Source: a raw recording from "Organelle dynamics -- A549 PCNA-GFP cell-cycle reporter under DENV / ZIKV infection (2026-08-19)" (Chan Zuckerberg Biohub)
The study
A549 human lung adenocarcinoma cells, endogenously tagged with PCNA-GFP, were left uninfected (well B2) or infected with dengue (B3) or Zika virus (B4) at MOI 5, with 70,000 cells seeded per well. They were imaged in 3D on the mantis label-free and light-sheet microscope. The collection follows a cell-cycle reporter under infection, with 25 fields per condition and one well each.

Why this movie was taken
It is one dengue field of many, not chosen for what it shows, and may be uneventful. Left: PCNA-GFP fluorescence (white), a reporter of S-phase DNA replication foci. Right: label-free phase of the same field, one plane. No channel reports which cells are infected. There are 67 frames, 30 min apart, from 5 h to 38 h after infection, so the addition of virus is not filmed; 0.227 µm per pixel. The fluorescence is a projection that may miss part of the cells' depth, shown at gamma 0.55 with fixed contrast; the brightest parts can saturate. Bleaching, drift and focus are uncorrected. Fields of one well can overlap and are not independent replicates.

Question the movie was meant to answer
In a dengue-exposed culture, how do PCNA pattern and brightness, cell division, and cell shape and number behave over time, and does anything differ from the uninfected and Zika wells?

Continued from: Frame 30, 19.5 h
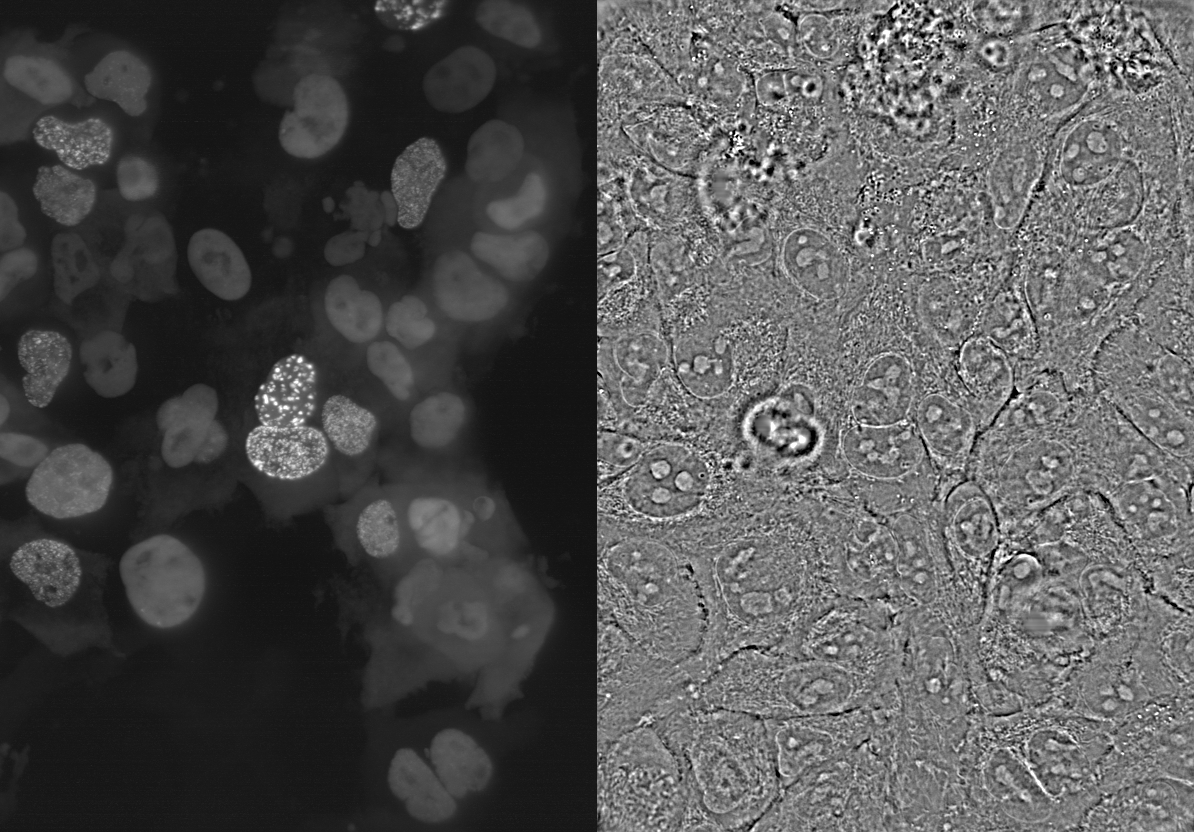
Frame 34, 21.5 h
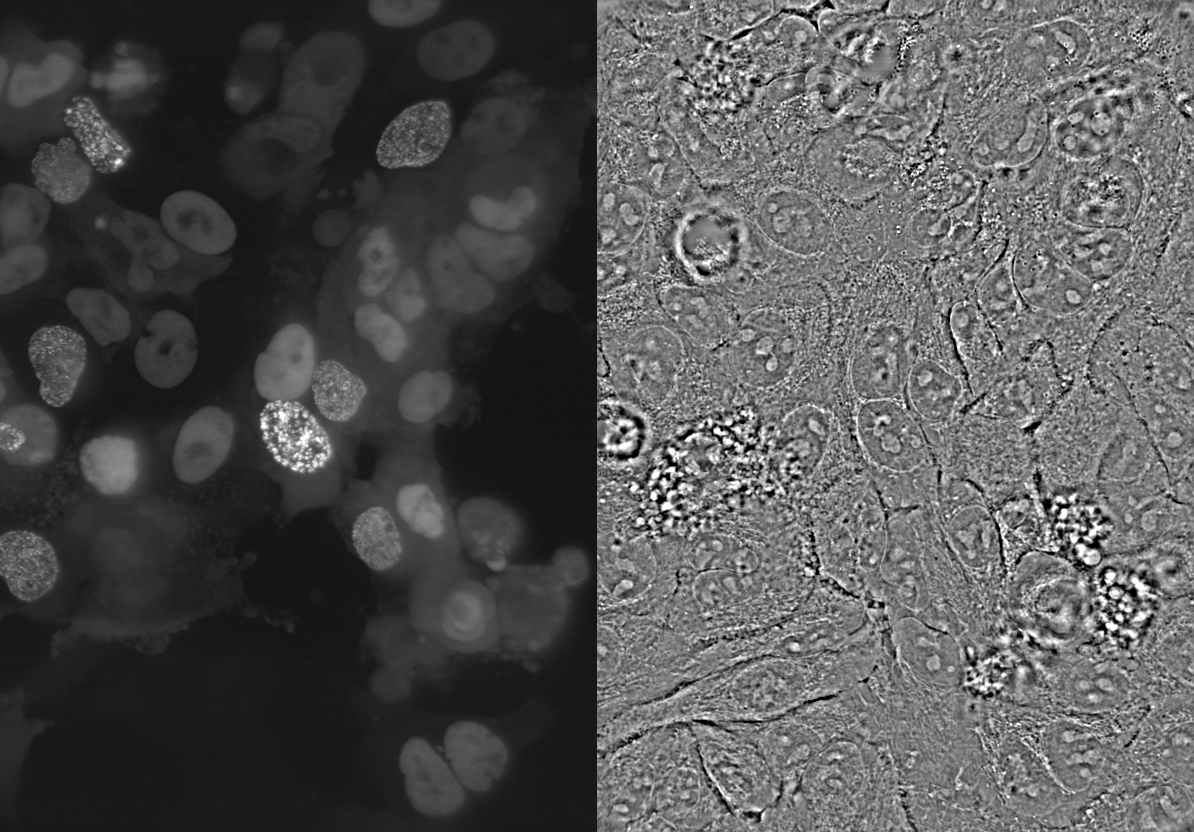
The long-G2 cell beside the gap finally enters mitosis, so its delay was not a permanent arrest. Its PCNA filled the whole contracted cell at 20.0 h after envelope breakdown, and two dim cells lay there by 20.5 h and were spreading by 21.0 h. If S ended near 13.5 h as traced, G2 lasted about six hours. The upper nucleus that cleared its foci at 16.5 h was at metaphase by 20.0 h, with a PCNA-poor plate, and appears to have left two dim daughters. Reporter-dark cells had also rounded at the lower edge.

The upper central nucleus shed nearly all its large foci within 30 min and its last pinpoint by 21.0 h, entering G2, while the lower one is still coarsening its foci.

Death also continues. The large nucleus at the left that began replicating at 11.5 h collapsed between 21.0 and 21.5 h into a small, bright one in a blebbing cell, resembling apoptosis. Its foci had faded to near-smooth by about 18 h without ever becoming coarse, so its replication probably stalled or was abandoned hours before it died. From 20.5 h, cells beyond the gap blebbed too. Such clustering could reflect infection or local stress; division and death are proceeding side by side.

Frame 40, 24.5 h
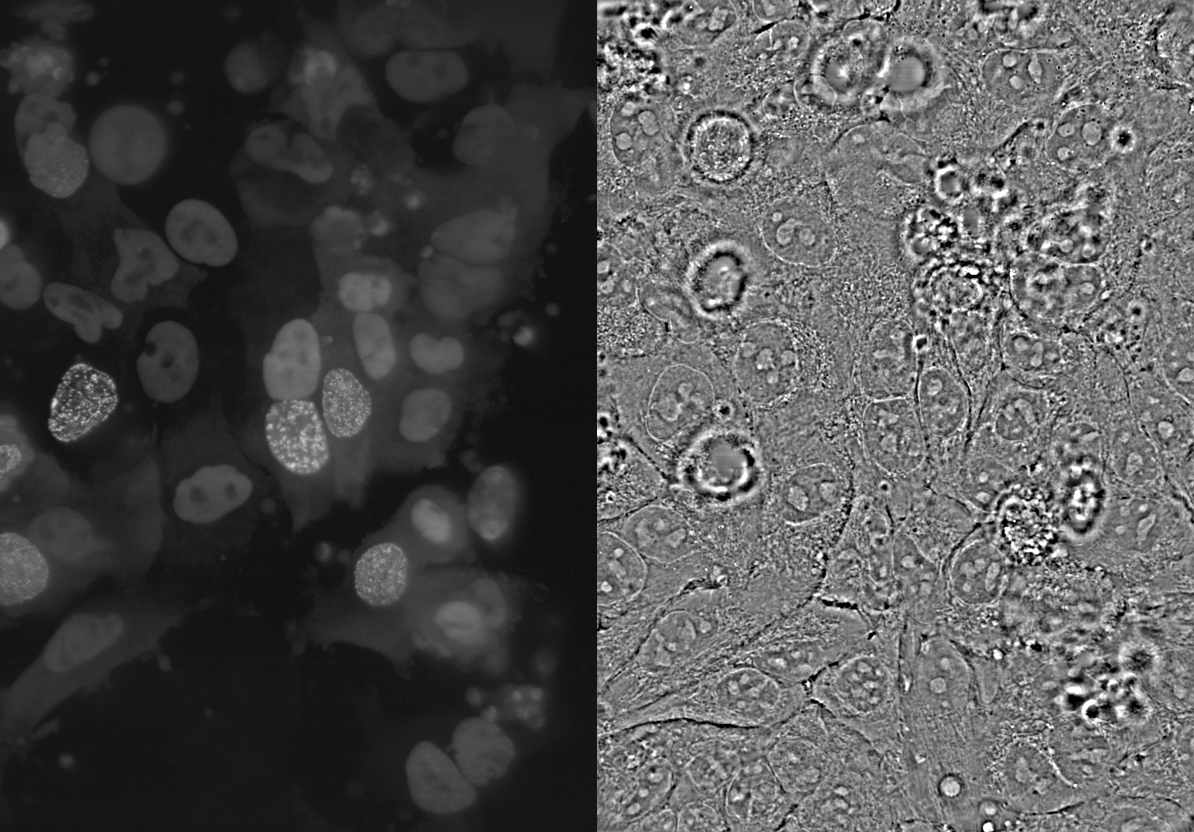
Death is now spreading through neighbouring cells of the upper sheet. An S-phase nucleus there, still large and full of PCNA foci at 22.0 h, shrank by 22.5 h and was a cluster of small round bodies by 23.5 h, which then dispersed. That is apoptotic-type nuclear fragmentation, about an hour and a half from an intact nucleus. Cells beside it bleb by 24.5 h. The nucleus that had collapsed at the left by 21.5 h lost its PCNA signal by 23.0 h, probably as the dying cell leaked or degraded it. Local spread of infection could explain the cluster, but so could shared stress.

Other cells still complete the cycle. The elongated upper-left nucleus shed its coarse foci between 22.5 and 23.0 h, and by 24.5 h PCNA fills a rounded cell, probably after envelope breakdown, making its G2 under two hours. The left-hand nucleus advances through S as its foci coarsen, while the lower central one remains in late S unusually long.

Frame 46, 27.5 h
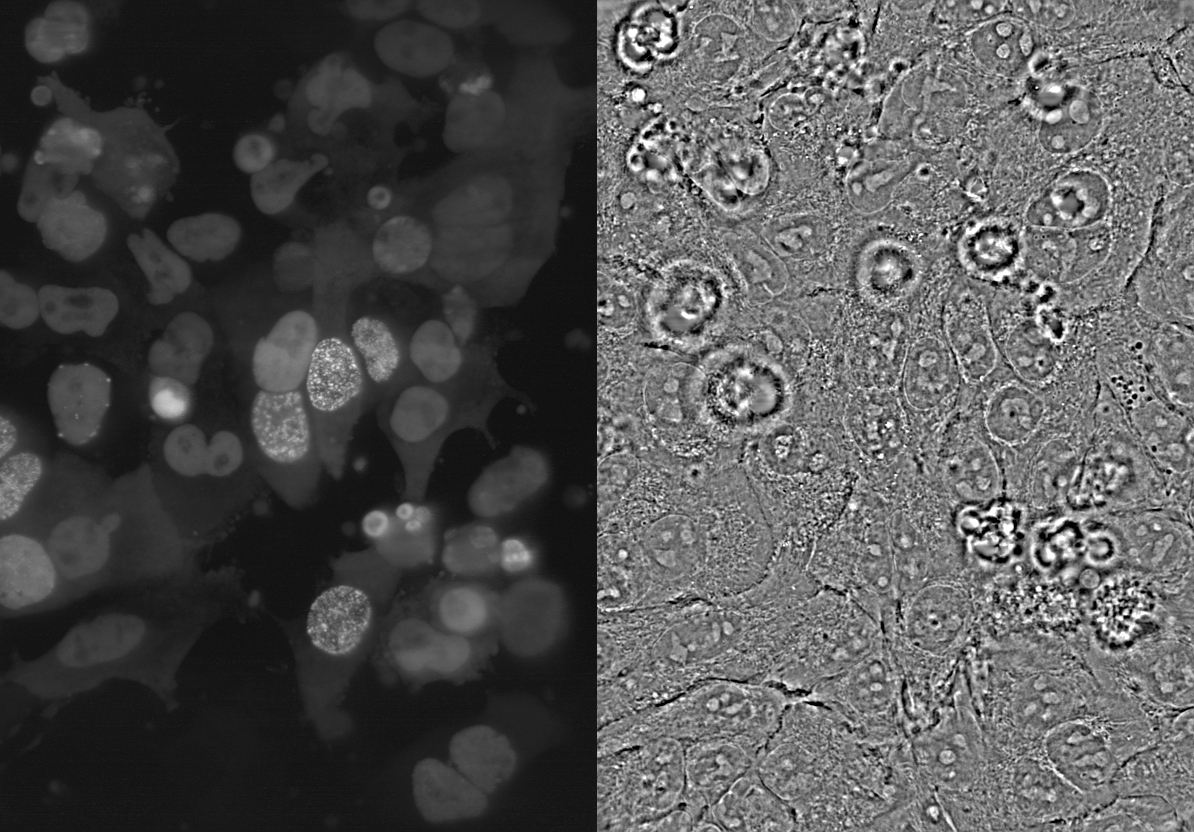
Replication still starts and finishes here, but several cells now progress unusually slowly while deaths accumulate. An elongated, smooth nucleus beside the central group loaded PCNA into bright patches between 24.5 and 25.0 h, so it entered S. The left-hand nucleus gathered large foci, lost most after 26.0 h, and by 27.5 h keeps only rim pinpoints, as expected if peripheral heterochromatin finishes last. By contrast, the lower central nucleus still holds late-S-like foci, and its upper neighbour, smooth since 21.0 h, has not divided. Slowed replication and a G2 delay are plausible, from infection or general stress.

The upper-left mitotic cell split into two round bodies by 25.0 h, but from 26.0 h its products lay as one ragged, spreading mass with PCNA throughout and no nucleus, so cytokinesis may have failed or the daughters overlap. Beside the gap, the bright lobed nucleus that had shown neither foci nor mitosis since 5.0 h broke into compact round bodies from 25.0 h, resembling apoptosis; it died after about twenty hours outside S phase. Another nucleus became bilobed but kept PCNA inside, so it deformed without an open mitosis.

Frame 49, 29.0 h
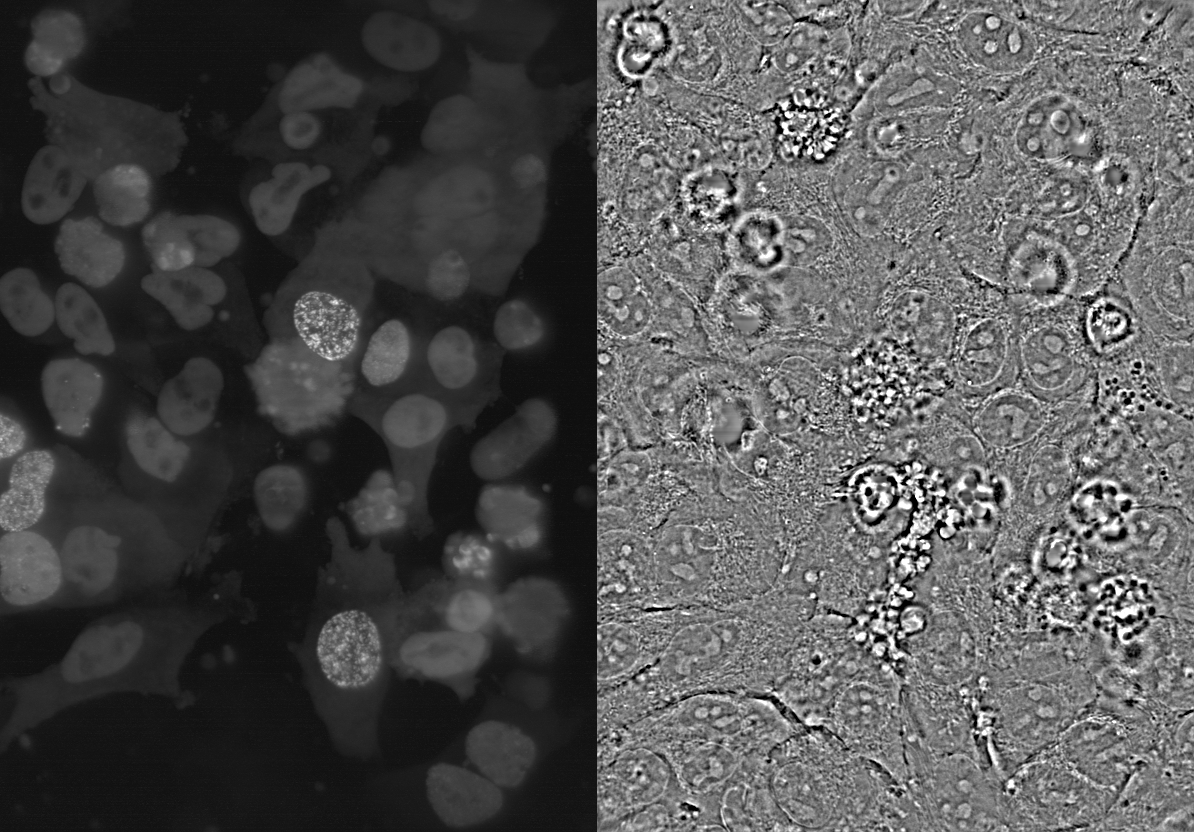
The two slow central nuclei, one smooth since 21.0 h and one held in late-S-like foci, collapse together here, so their delay preceded death rather than mitosis. By 28.0 h they had drawn into one lobed, bright mass in a blebbing region, and by 29.0 h PCNA was diffuse through a heavily blebbed body, consistent with nuclear breakdown in apoptosis. They may have shared a cytoplasm, although their different PCNA patterns suggest two neighbours. Unresolved replication stress or infection could underlie both delay and death; neither is shown.

The adjacent S-phase nucleus survives, and its foci become brighter and more separate, so replication is advancing. The smaller nucleus beside it instead loses foci contrast from 28.5 h, without a clear coarse stage; clamp unloading, stalling or focus are all possible. The bilobed nucleus rounded back into a single oval by 29.0 h, supporting reversible deformation rather than division. Blebbing also persists beside the gap, and no clear mitosis appears.

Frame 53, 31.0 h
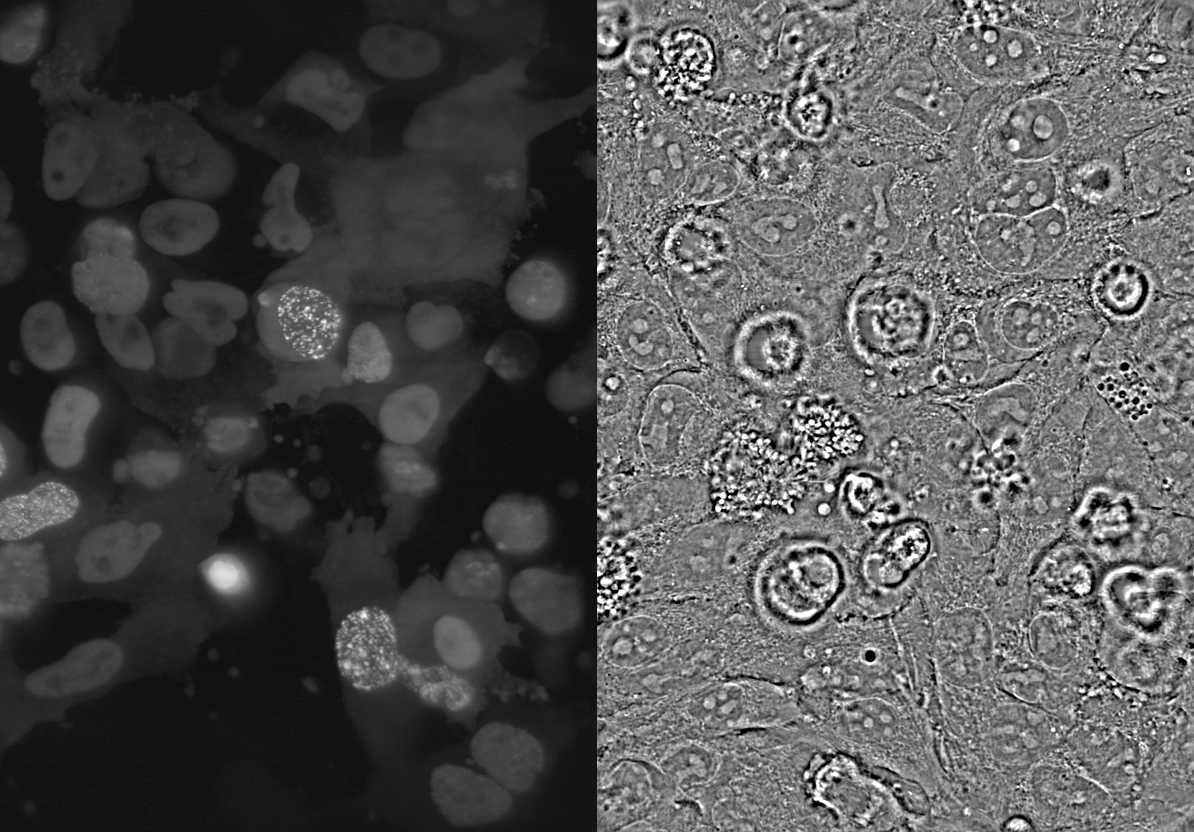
Death now takes neighbouring cells in quick succession while replication continues beside them. At the left edge, a large nucleus collapsed between 29.0 and 29.5 h into small bright bodies in a blebbing cell. Two adjacent nuclei left of centre, smooth and so in G1 or G2, were still distinct at 30.5 h; by 31.0 h both were shrunken in violently blebbing cells, resembling apoptosis. One had been bilobed and regained an oval outline shortly before, and the other had become indented, so nuclear deformation preceded both deaths and may have been an early sign of stress. Again, infection spread and shared stress both fit.

Right of the gap, a smooth nucleus gained faint PCNA foci by 29.5 h and many by 30.0 h, so it probably entered S, even as it stretched into a narrow extension. The central S-phase nucleus keeps separating its foci while the neighbouring corpse rounds up against or over it. The left-hand nucleus lost its rim pinpoints, consistent with G2.

The very bright round cell shifted across the sheet, so it is probably a loose dead cell rather than one condensing in place. I see no clear mitosis.

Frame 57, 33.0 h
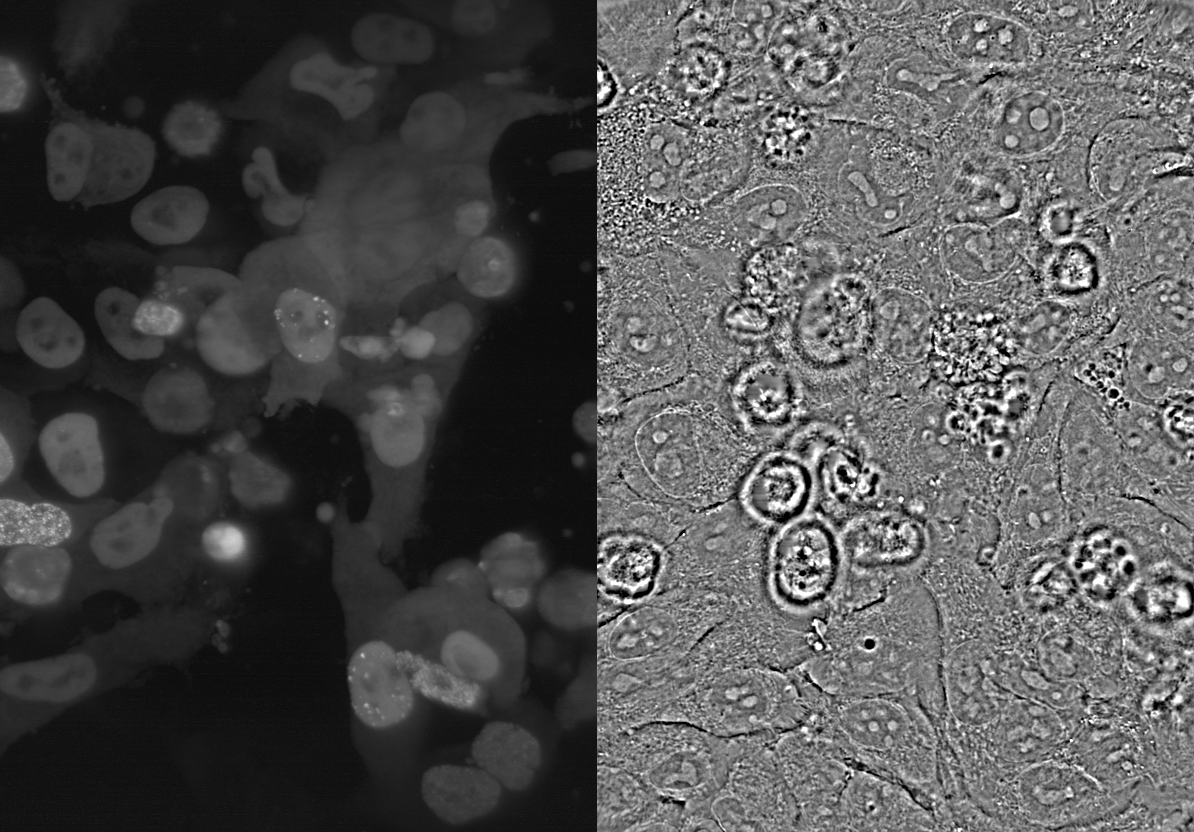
Two S-phase cells finish replicating in the same half hour. In the central nucleus, the PCNA foci grew larger and sparser until 32.5 h, then most clamps left chromatin by 33.0 h, leaving a smooth nucleoplasm with dark nucleoli and rim pinpoints. The large nucleus below the gap did the same, so S-phase completion remains abrupt and probably ends at peripheral heterochromatin. The narrow nucleus beside it is still replicating.

The small nucleus next to the central one took another course. It stayed finely textured without a coarse-foci stage, then between 32.5 and 33.0 h broke into compact lumps in a blebbing cell, resembling apoptosis. That favours stalled replication over normal completion, though it does not prove it.

In the upper-left cluster, a large, nearly smooth nucleus that had been lying beneath an already rounded dead cell disappeared between 32.5 and 33.0 h, leaving a small, very bright body in a blebbing cell, another apoptosis-like collapse. The pair dying at 31.0 h broke into scattered bodies. I see no clear mitosis. Replication still completes beside repeated deaths, so any dengue effect looks uneven between cells, and its cause remains untested here.

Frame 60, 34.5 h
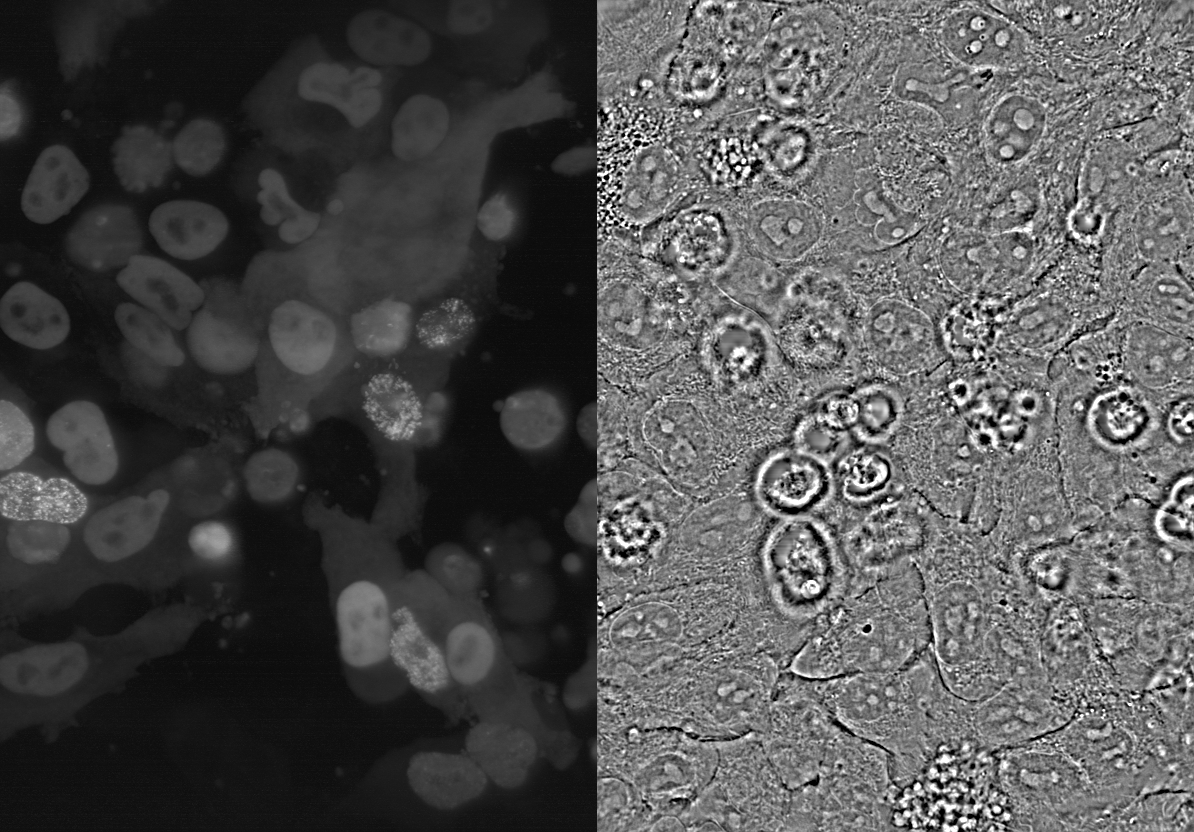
Two more cells start copying their DNA, abruptly. The nucleus between the gap and the dark area beyond it was smooth at 33.0 h, faintly textured at 33.5 h and packed with PCNA foci by 34.0 h. Its upper neighbour did the same between 34.0 and 34.5 h, so both were in G1 and loaded clamps at many origins within about an hour or less. The central nucleus and the one below the gap lost their last rim pinpoints by 33.5 h, supporting completed replication and G2. The narrow nucleus is still replicating, despite having been pinched into two connected lobes and then widening.

In the dying cell next to the central nucleus, PCNA left the compact lumps and spread through a blebbing body by 33.5 h, probably as the nuclear barrier failed, and the body had tightened by 34.5 h. At the lower edge a reporter-dark cell blebs violently by 34.5 h, so PCNA signal alone undercounts deaths. I see no clear mitosis; late S entry argues against a uniform G1 block, but infection remains unreported in individual cells.

